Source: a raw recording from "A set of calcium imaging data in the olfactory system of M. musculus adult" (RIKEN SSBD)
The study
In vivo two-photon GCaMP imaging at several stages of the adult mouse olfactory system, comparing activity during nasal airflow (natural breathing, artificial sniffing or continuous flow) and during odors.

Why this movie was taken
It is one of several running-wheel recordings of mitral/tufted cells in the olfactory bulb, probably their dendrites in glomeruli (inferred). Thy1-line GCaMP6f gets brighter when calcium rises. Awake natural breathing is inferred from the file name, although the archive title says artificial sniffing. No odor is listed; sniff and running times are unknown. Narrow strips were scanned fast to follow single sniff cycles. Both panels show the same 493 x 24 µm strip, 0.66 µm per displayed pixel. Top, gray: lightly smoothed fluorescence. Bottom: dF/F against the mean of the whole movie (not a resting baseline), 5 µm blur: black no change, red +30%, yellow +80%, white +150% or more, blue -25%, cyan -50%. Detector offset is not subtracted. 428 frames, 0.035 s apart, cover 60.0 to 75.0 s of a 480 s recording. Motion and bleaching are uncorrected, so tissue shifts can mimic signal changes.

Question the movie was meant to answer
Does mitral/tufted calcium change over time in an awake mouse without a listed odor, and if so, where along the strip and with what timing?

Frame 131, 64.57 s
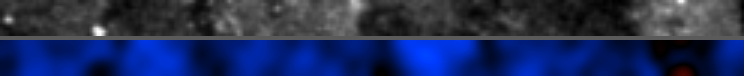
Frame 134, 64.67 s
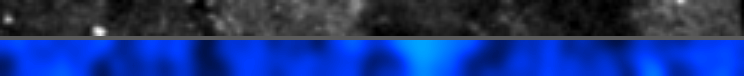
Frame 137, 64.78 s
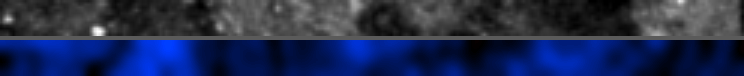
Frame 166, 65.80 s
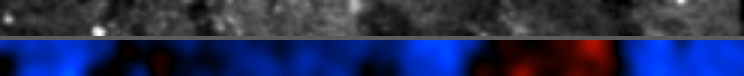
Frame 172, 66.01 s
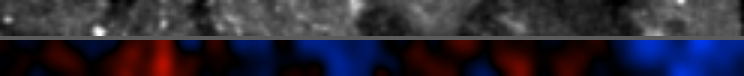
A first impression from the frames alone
Pauses in the beat may be quantized: activity returns near two beat periods after the last crest. By the notes' timings, the last crest before each trough and the following recovery in the strongest beat follower are about 0.32 s (64.46 to 64.78), 0.35 s (65.62 to 65.97), 0.32 s (72.05 to 72.37), 0.32 s (73.77 to 74.09) and 0.28 s (74.23 to 74.51) apart, against a usual spacing of 0.15 to 0.18 s. Intervals clustering near twice the period look like one cycle dropped from a rhythm that keeps its phase, not breaths of arbitrary length. Inference: the respiratory or stepping oscillator keeps running while one inhalation is too shallow to drive the glomeruli, or the bulb fails to follow one cycle. The pattern rests on five pauses, on recoveries that are not all clear crests, and on 0.035 s sampling.

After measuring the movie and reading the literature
Pauses in the smell-centre beat: quantization not shown
In one awake mouse recording the roughly 6-per-second calcium beat of the olfactory bulb pauses for about a third of a second, near two beats when the whole strip is timed, but not in the zones originally named and not in 43 pauses from three sister movies, so ordinary variable breathing remains the simpler account.

Three tests the claim needs could not be run: nasal airflow, wheel position and the full 480 s are unavailable. The phase test came out against it.

What is seen: a calcium beat of about 0.162 s per cycle in an awake mouse's olfactory bulb, interrupted by pauses at 64.7, 65.9, 72.3, 74.0 and 74.4 s. Brightness falls across several patches, then rises steeply. Lateral tissue shift does not explain this; axial motion is untested.

The reader proposed that pauses last two beats because one cycle drops from a clock that keeps running. By crests, only 2 of 5 pauses are near two periods. By steepest rises over the whole strip, 8 gaps average 0.324 s and cluster near two periods, with p below 0.05 in 4 of 6 detector settings. This cluster is tighter than its sister movies would give by chance draws in most settings, which speaks for the reader. But in the zones the claim names it disappears: cosine -0.05 (n=6), 0.14 (n=7) and -0.26 (n=8), although the mean gap stays near 0.32 s. Averaging over the strip may therefore have helped to make it.

The three sister movies show pauses too, and 43 gaps without preference for whole beats (cosine -0.02; simulated dropped beats fall that low in 0.1% of runs, or 2.5% without gaps under 1.5 periods). Movie 12 by itself does not exclude dropped beats, and its slow run of 0.30-0.41 s intervals can be read either way.

Phase is not visibly kept: 4 testable returns in the main movie arrive at 2.14-2.49 predicted cycles, against 1.94 +/- 0.17 in regular beating. Four events are few and the control fails in movie 12. On average no small bump appears within the gap (8 main, 23 sister gaps), so a weak but effective inhalation is not supported; an ineffective one remains possible.

The simplest account, inferred and not measured, is variable breathing: a longer cycle lets calcium decay further. Gap and depth correlate at 0.67-0.91 in the sisters but only -0.02 to 0.56 in the main movie.

The nearest opened paper, PMC3610170, already reports fast irregular breathing in awake mice whose mitral/tufted calcium largely follows sniff timing. PMC7378796 shows sniff locking without odor. Breathing phase resets after imposed perturbation (PMC5971373), and breaths are not phased to strides (PMC7707822). Only the possible two-beat cluster in this one recording is left as new, and I give it 9%. The source paper could not be opened.

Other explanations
1. One cycle dropped from an oscillator that keeps phase: about 10%. For: 8 whole-strip gaps near two periods, tighter than the sisters. Against: named zones, 43 sister gaps, phase forecast (n=4). Brief perturbation of brainstem rhythm neurons resets breathing phase (PMC5971373), though noisily in awake mice and under imposed stimulation.

2. A weak inhalation, or the bulb failing to follow one: about 4%. Against a weak inhalation: no mid-gap bump. A wholly ineffective inhalation cannot be excluded without airflow. The pauses span several patches together, which favours shared input.

3. Stepping rhythm: about 2%. Running mice do not phase breaths to strides on a treadmill (PMC7707822); untestable here without wheel data.

4. Tissue movement: about 4%. Lateral shift is sub-pixel and nearly uncorrelated with brightness. Axial motion is untested; there is no calcium-independent channel. The bright spot stays at 1.0 but may be clipped, and dark gaps also dim to 0.66-0.80, which blur or neuropil could cause but which does not help exclude axial motion.

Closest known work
PMC3610170 (opened, passages), nearest: awake mice breathe fast and irregularly, and fluctuating M/T calcium is largely predicted by sniff timing. Same: shared signal following irregular sniffs. Differs: GCaMP2, odors given, no pause-length analysis in the passages read.

PMC7378796 (opened, passages): sniff-locked activity without odor, awake and anesthetized; its M/T GCaMP6f imaging was in anesthetized mice, with awake imaging of sensory axon terminals. Differs: no pause-phase analysis in the passages read.

PMC5971373 (opened, passages): optogenetic resetting of breathing phase; no bulb imaging.

PMC7707822 (opened, passages): breaths not phased to strides; no bulb imaging.

Left as new: only the possible near-two-beat clustering in this one recording, which is not established. Searches in checks returned no paper on integer-multiple bulb pauses.

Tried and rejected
Tests that could not be run: airflow or wheel comparison, the full 480 s, a calcium-independent channel, axial motion.

Crest timing was rejected because recoveries are often shoulders. Long intervals without a depth rule were rejected because missed small beats create false multiples. In synthetic traces gap length was recovered within about 0.009 s, so 0.035 s sampling is not the main limit, but with about 6.5 gaps dropped-beat and continuous processes overlap (cosine 5-95%: -0.20 to 0.72 against -0.40 to 0.49). The first estimate for the main movie (cosine 0.48, p=0.04, 33% power) used a slightly different local period; a check supersedes it. The phase-forecast control works in the main movie (cosine 0.54) but fails in movie 12 (0.01).

Averaging and excerpting: whole-strip averaging yields the cluster and zone averaging does not, so averaging could have produced it. The depth rule removes short gaps, and the 15 s excerpt leaves 8 events. Smoothing and the dF/F display do not create the pauses, which are in the gray panel.

